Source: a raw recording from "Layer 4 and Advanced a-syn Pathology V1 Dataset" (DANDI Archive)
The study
Alpha-synuclein preformed fibrils, which seed Lewy-like aggregates, were injected into mouse primary visual cortex (V1), and neuronal calcium was imaged there in vivo months later. The file does not say whether this mouse got fibrils or was a control.

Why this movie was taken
It is one of many recordings collected to follow V1 activity at an advanced stage, here 11 months after injection, in live Thy1-jRGECO1a mouse 1165. The run is labelled DG, read as drifting gratings; stimulus times are not stored. Two-photon imaging of jRGECO1a, a red calcium indicator in excitatory neurons that brightens when they fire; it does not label aggregates. Left: fluorescence, fixed contrast. Right: same field, rise above each pixel's 30th percentile in this clip, black 0% to white +62%; fine speckle is noise, embossed edges are tissue motion. The clip is 0 to 59.6 s of a longer run (raw frames 375-974 of 1500, 10 Hz), 150 frames, each averaging 4, about 0.4 s apart, rigidly aligned and smoothed in time and space, so brief events are blurred. Scale not recorded; the picture may be rotated or mirrored. Not chosen for its content; it may be uneventful.

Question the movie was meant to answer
Which cells, if any, change in calcium signal during the run, when and where?

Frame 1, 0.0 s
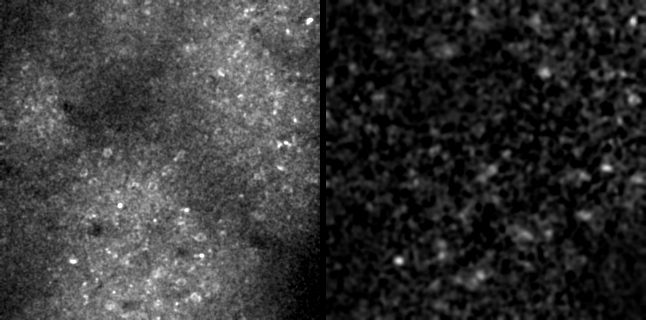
Excitatory neurons of mouse visual cortex fill this field, and at this first moment only a scattered few hold calcium clearly above their own low level. Normally, thalamic and local synaptic input drives these cells to spike. Voltage-gated channels then admit calcium, which binds jRGECO1a and brightens it, and pumps and exchangers clear it over the following fraction of a second to seconds. Many V1 neurons prefer one grating orientation or direction, so a given stimulus should recruit a sparse, changing subset.

Several cell bodies appear as small rings, because the indicator fills the cytoplasm and is largely kept out of the nucleus. The haze between them is neuropil, the mesh of dendrites and axons. The broad dim areas probably lie beneath surface vessels that absorb light, and the small dark holes may be vessels in cross-section. The compact bright dots could be dendrites cut across or jRGECO1a held in lysosomes, which is known in this indicator [PMC4846379, PMC6181368], so brightness alone does not mean firing.

In the rise map, a few compact spots stand out, most clearly one low in the left half and one near the right edge, over haze that is itself slightly raised across the field. One frame cannot tell whether they are rising or decaying. Fibril-seeded pathology could alter excitability, but nothing here reveals this mouse's treatment.

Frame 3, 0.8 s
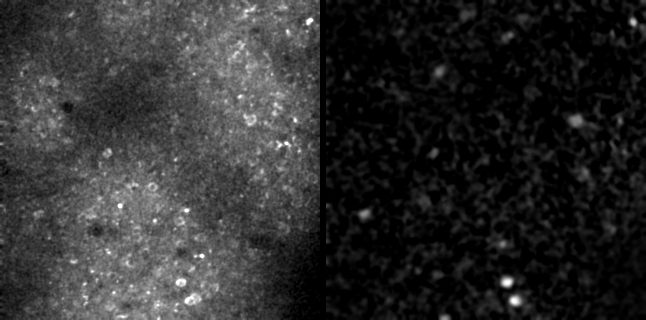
A small group of excitatory neurons has just taken in calcium, most strongly two neighbouring cells low in the field. Their cell bodies were already faintly visible as rings, and between 0.4 and 0.8 s they brightened in place while their nuclei stayed dark. This fits cytoplasmic jRGECO1a binding calcium after a burst of spikes. A ring-shaped cell in the right half and a weaker spot toward the left edge rise in the same step, while the surrounding neuropil does not. The response is therefore sparse, as expected if a few cells share a preferred stimulus or local input, though spontaneous firing would look the same.

The two spots singled out at the start were already fading at 0.4 s and have now lost most or all of their signal, and the haze fell with them. Compact dots that do not respond keep their contrast within about 2% over the same moments. Falling calcium at the end of a shared rise therefore explains the fading better than a focus shift does.

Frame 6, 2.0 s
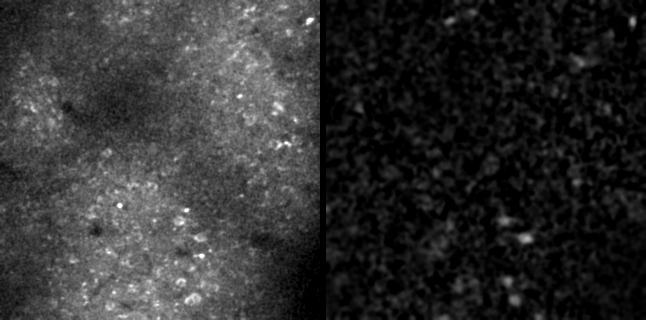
The pair of active neurons has peaked and is now falling back, while another cell just above them takes over as the clearest riser. The pair's calcium signal climbed until about 1.2 s, stayed high at 1.6 s and had more than halved by 2.0 s. In Thy1-jRGECO1a mice the indicator's signal halves in roughly 0.1 to 0.2 s after a response [PMC6181368], so the plateau probably means that spiking continued and then stopped. The ring-shaped cell in the right half peaked with them but began to fade sooner. The new cell was faint at 1.2 s, brightened by 1.6 s and stays raised, and a ring a little above it brightens too, so activity may be passing to a different small subset. With no stimulus times, this cannot be tied to a grating.

The pair, the right-hand ring and the spot near the left edge all drop in the last step, although they lie far apart. Compact dots that do not respond lose only about 3% of their contrast, so a slight blur can explain little of the fall. The responders more likely lost a shared drive together.

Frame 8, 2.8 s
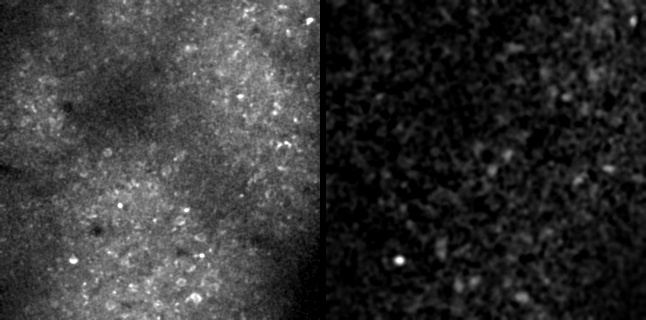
A neuron in the lower left part of the field, well away from the earlier pair, now shows the strongest calcium rise. It is the compact source that was already raised and fading when the movie opened. It was barely visible at 2.0 s, distinct by 2.4 s and much brighter by 2.8 s, consistent with continuing spikes adding calcium faster than it is cleared. Its signal is compact, with no clear dark nucleus, so it could be the edge of a cell body or a dendrite cut across.

The cell that rose after the pair has meanwhile lost most of its signal, so its activity was brief. From 2.4 to 2.8 s several weak sources near the centre and in the right half strengthen, the haze starts to lift, most visibly on the right, and a cell beside the lower member of the pair begins to brighten. Rises in separate cells and in the neuropil together suggest the start of shared synaptic input. Non-responding dots sharpen by only about 5%, so motion or focus can account for little of it.

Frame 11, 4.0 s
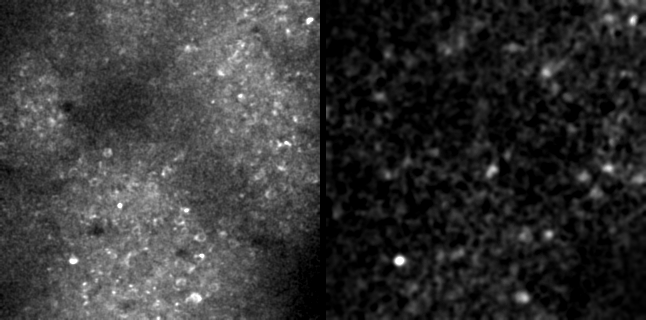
Neuropil and scattered excitatory neurons now rise together across the field, a shared wave that peaks at 3.2 to 3.6 s and is subsiding by 4.0 s. The compact lower-left source holds its calcium high throughout, probably because spiking continues or the indicator is near its brightest. A neuron in the upper right part of the field climbs from 2.8 s, peaks near 3.6 s and is slightly lower at 4.0 s. From 3.6 s a short, faint streak trails from it, perhaps a dendrite filled with calcium by back-propagating spikes, although a process drifting into focus would look similar.

A bright cell low in the field peaks at 3.2 to 3.6 s and is declining by 4.0 s. It touches the lower cell of the opening pair but is a separate neighbour, so this is a new responder. Non-responding dots do not brighten or sharpen during the wave, which favours shared synaptic input to dendrites and axons over a depth shift.

Near the centre, one spot strengthens as another fades. Both were raised at 2.8 s and they lie too far apart for a small tissue movement to turn one into the other, so they are probably two sources with different timing.

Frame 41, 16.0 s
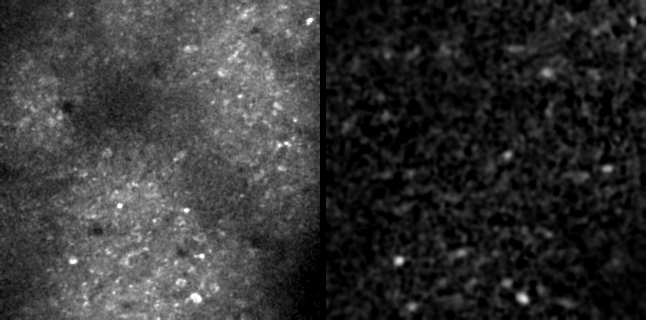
Excitatory neurons and the neuropil around them now rise and fall together about every 4 s. After the rise at 3.6 s the field peaks again near 7.4 and 11 s and more weakly near 16 s, with troughs near 5.6, 8.6 and 12.8 s. Compact dots that do not respond keep nearly the same contrast through these cycles, so repeated depth shifts or changes in blood absorption are unlikely. Gratings shown on a fixed schedule could pace the network this way, although stimulus times are not stored.

Cells join at different moments. The compact lower-left source returns near 8, 12 and 16 s, and the bright low cell near 8 s and, more strongly, 15.6 s. Others fire between the field's peaks: a low cell to the right of the bright one is strong from 4.8 to 6.8 s, and sources near both side edges are raised around 6 to 7 s. At 13.6 to 14.4 s a source near the left edge, three in the right half and two ring-shaped cells in the lower half rise together. The left and right groups are mostly gone by 15.2 s, while the lower two outlast them, fitting a shared input followed by different amounts of spiking.

Outlines soften at 16.0 s as the tissue begins to smear slightly, so fading rings at that moment need not mean falling calcium.

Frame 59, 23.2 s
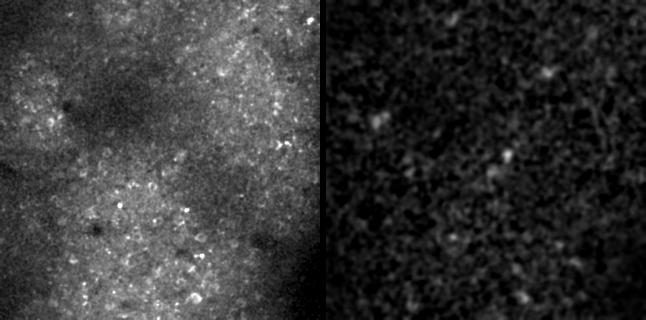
The excitatory network reaches its strongest shared rise so far just after the tissue stops moving, and then separate small groups of neurons become active. From 16.0 to 18.8 s cell outlines smear into parallel streaks, most at 18.4 s, as if the animal moved. By 19.2 s the outlines are nearly sharp again and the neuropil is raised everywhere, most in the right half and least in the upper left around the central shadow. Running is known to enlarge V1 responses to visual stimuli [PMC5030095], so arousal may have added to the repeating input, but no running record is available. Two neighbouring sources in the lower right part peak at 19.6 to 20.0 s and are nearly gone by 20.8 s.

The next responses are better evidence of local firing, because they grow while the field stays low and sharp. A cell beside the small dark hole in the lower left, probably a vessel, rises weakly with the haze, then strongly from 20.8 s, peaks near 21.6 s and is nearly gone by 22.8 s. A cluster near the left edge rises with it. The compact lower-left source is silent over these seconds, which sharp landmarks make a true loss of calcium signal.

At 23.2 s the next shared rise has begun, about 4 s after the last. The haze, the central and upper-right sources and the bright low cell climb together.

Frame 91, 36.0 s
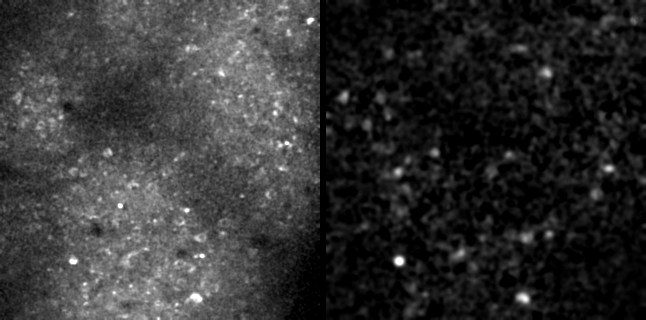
Shared input keeps returning to the excitatory network about every 4 s, and different neurons answer on and between its peaks. The field peaks near 23.6, 27.6, 30.8 and 35.6 s, and falls to its lowest level so far at 32.4 to 33.2 s. Central and upper-right sources rise with each peak. The bright low cell responds strongly near 28 and 35.5 s, weakly near 23.6 s and barely near 31 s, so the drive reaching it differs from cycle to cycle. Non-responding dots hold their contrast within several per cent, so these repeated swings are not explained by focus.

Other cells fire in the gaps. A cell in the lower half is bright near 25 s and one near the right edge near 26.4 s. The right-edge cell leads again from 32.8 s, peaks with its neighbours at 33.6 to 34.0 s while the haze is almost absent, and is gone by 35.2 s. The compact lower-left source rises with them, loses about two thirds of its signal by 34.4 s, then returns stronger from 35.2 to 36.0 s as the haze comes back.

Two separate rises, the first with little brightening around it, favour real firing there, probably two bursts of spikes. A faint elongated patch low in the field near 35.6 s may be an active dendrite or a process in focus.

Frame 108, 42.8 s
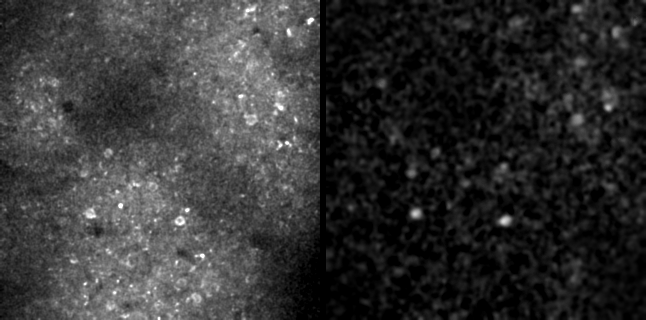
The neuron beside the small lower-left hole, probably a vessel, fires in two separate episodes. This is the cell that was active near 21 s. Its calcium is high from 38.4 to 39.6 s, declining at 40.0 s and nearly gone by 40.4 s, then returns at 42.4 s and is stronger at 42.8 s. The sources prominent at 36.0 s have cleared, so activity moves among cells rather than persisting in a fixed hyperactive set.

The shared rhythm continues: the haze builds to about 39.6 s, nearly vanishes from 40.4 to 41.2 s and then recovers, while non-responding dots keep their contrast. A lower cell to the right of the bright low cell rises with that peak. In the dark interval the right-edge cell that led at 33.6 s brightens again, strongest at 41.2 to 41.6 s, which makes local spiking likely. The upper member of the opening pair rises moderately alongside it.

A ring with a clear dark nucleus, right of the vessel-side cell, is raised near 38 s and more strongly at 42.4 s, and has declined only a little. It is the upper of the two rings active near 14 s. Repeated brightening in place with a dark nucleus suggests cytoplasmic calcium after spiking.

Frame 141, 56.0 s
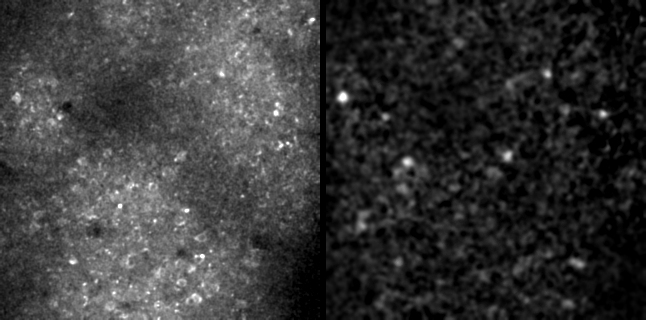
Excitatory neurons fire some of their strongest bursts here, during and after a second spell of tissue movement. After a shared rise near 43.6 s, outlines smear from 44.4 to 46.8 s, probably because the animal moved. The haze then climbs to a high, broad peak at 47.6 s that lasts past 49 s, as might happen if arousal strengthened the input. Fine structure stays slightly different afterwards, so a small lasting depth change is possible.

The upper cell of the opening pair has its two strongest episodes, from 46.4 to 47.6 s and from 49.6 to 51.2 s. The second rises while the haze falls, which makes local spiking the best explanation. Its former partner joins only the first, and moderately. The bright low cell is high near 48 s and again at the shared peak near 51.6 s, while a cell left of centre brightens alone near 49.8 s. The vessel-side cell and dark-centred ring had cleared by 44 s.

By 52.8 s almost everything is low. A source beside the earlier right-edge cell nevertheless rises by 53.6 s and stays raised through the dim period, so it too is probably spiking. The haze and the central and upper-right sources return at 55.2 to 55.6 s, about 4 s after the last peak. A cell near the left edge, not the one active near 14 and 21 s, then climbs steeply to 56.0 s, while the haze eases after 55.6 s.

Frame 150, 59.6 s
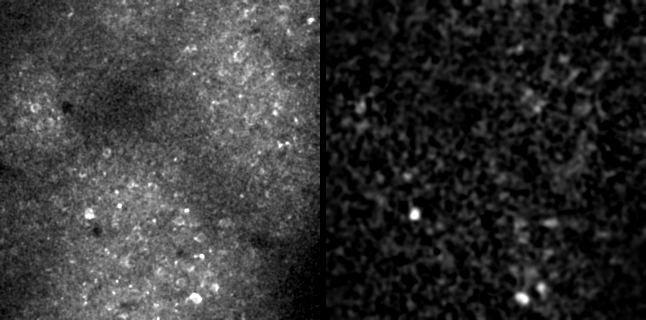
Activity passes from a neuron near the left edge to the vessel-side cell, then to two neighbours low in the field. The left-edge cell holds its calcium high from 56.0 to 57.6 s, probably through continued spiking, and has lost most of it by 58.4 s. Other sources, two at the top of the field and two in the lower left, are raised around 56.8 s and weaken over the next second or so. Non-responding dots keep their contrast, so these scattered rises probably reflect firing. The upper cell of the opening pair is moderately raised near 57.2 s and silent by the end.

The vessel-side cell, the one active near 21, 39 and 42.8 s, is bright by 58.4 s and stays so. Two low neighbours begin to rise at 59.2 s and are strong by 59.6 s while the haze is only starting to lift. One is the bright low cell seen near 15.6, 28, 35 and 48 s, and the other is the cell to its right that also rose near 7.6, 39.6 and 52 s. Neither belongs to the opening pair. They start about 4 s after the last shared rise, where the next would be due. This fits sparse, repeated firing by particular excitatory cells, but without stimulus times neither tuning nor a fibril effect can be inferred.

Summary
Excitatory V1 neurons work here as a sparse, changing ensemble paced by a shared rhythm of about 4.0 s. Synaptic input lifts the neuropil across the whole field and makes a few cells spike; calcium enters and brightens cytoplasmic jRGECO1a, and most episodes are over within 1 to 3 s. The field peaked near 3.6, 7.4, 11, 16, 19.4, 23.6, 27.6, 30.8, 35.6, 39.6, 43.6, 47.6, 51.6 and 55.5 s. Its brightest fifth of frames was about 13% above its dimmest fifth.

Some sources follow these peaks. The compact lower-left source returned in most cycles, with extra bursts near 26, 33.6 and 46 s. The bright low cell was strong near 3.4, 15.6, 28, 35.4, 48 and 59.6 s and weaker in several other cycles. Others fire mostly between peaks, including the dark-centred ring (near 11, 15, 35, 38 and 42.4 s) and a right-edge cell (near 6.5, 26.4, 33.6, 41.2 and 46.8 s). The upper cell of the opening pair, also seen in the kymograph, was strongest near 1.2, 46.8 and 50.4 s. The final pair shares no member with the opening pair. Tissue smeared sideways at 16.0 to 18.8 s and 44.4 to 46.8 s, probably because the animal moved.

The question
Largely answered for which cells, when and where. A minority of cells change clearly. The best cases are the vessel-side cell (near 21.6, 29, 39, 42.8 and 58.4 to 59.6 s), the dark-centred ring, the bright low cell and the upper cell of the opening pair. They brighten in place while most neighbours stay low, which favours spiking. The field-wide swings are better explained by neuropil input than by depth or absorption, because stable bright dots kept their contrast within about 2% between bright and dim frames. Single weak changes during the two movements remain uncertain. Without stimulus times or known treatment, the movie cannot show tuning or a fibril effect.

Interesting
1. The rhythm is probably stimulus-locked. Four other grating runs, from this mouse and two others, also peak at 3.94 to 3.99 s, while one spontaneous run from another mouse does not. Neuropil in mouse V1 is known to respond reliably to gratings [PMC5519560]. The rhythm is secure; its cause is moderately so. Test against stimulus logs and a calcium-insensitive reference channel.

2. About 55% of 99 local sources keep time with the 4 s rhythm, against 3% in the spontaneous run. Most follow the shared peak and a smaller group comes about half a cycle later. These could be responses to different parts of each trial, such as onset and offset, and cells that skip cycles may prefer particular gratings. Both are guesses. Test with trial-aligned responses and blank trials.

3. The two highest field-wide peaks, near 19.4 and 47.6 s, directly follow the two movements. Running is known to enlarge V1 visual responses [PMC5030095], but two cases prove little. Test with running and pupil records.

4. Several compact dots stay bright with little relative rise. They may be indicator in lysosomes, known for jRGECO1a [PMC4846379], lipofuscin or cut processes. Low confidence on identity. Test with spectral imaging, z-stacks, and LAMP1 and phospho-synuclein staining of the same field.

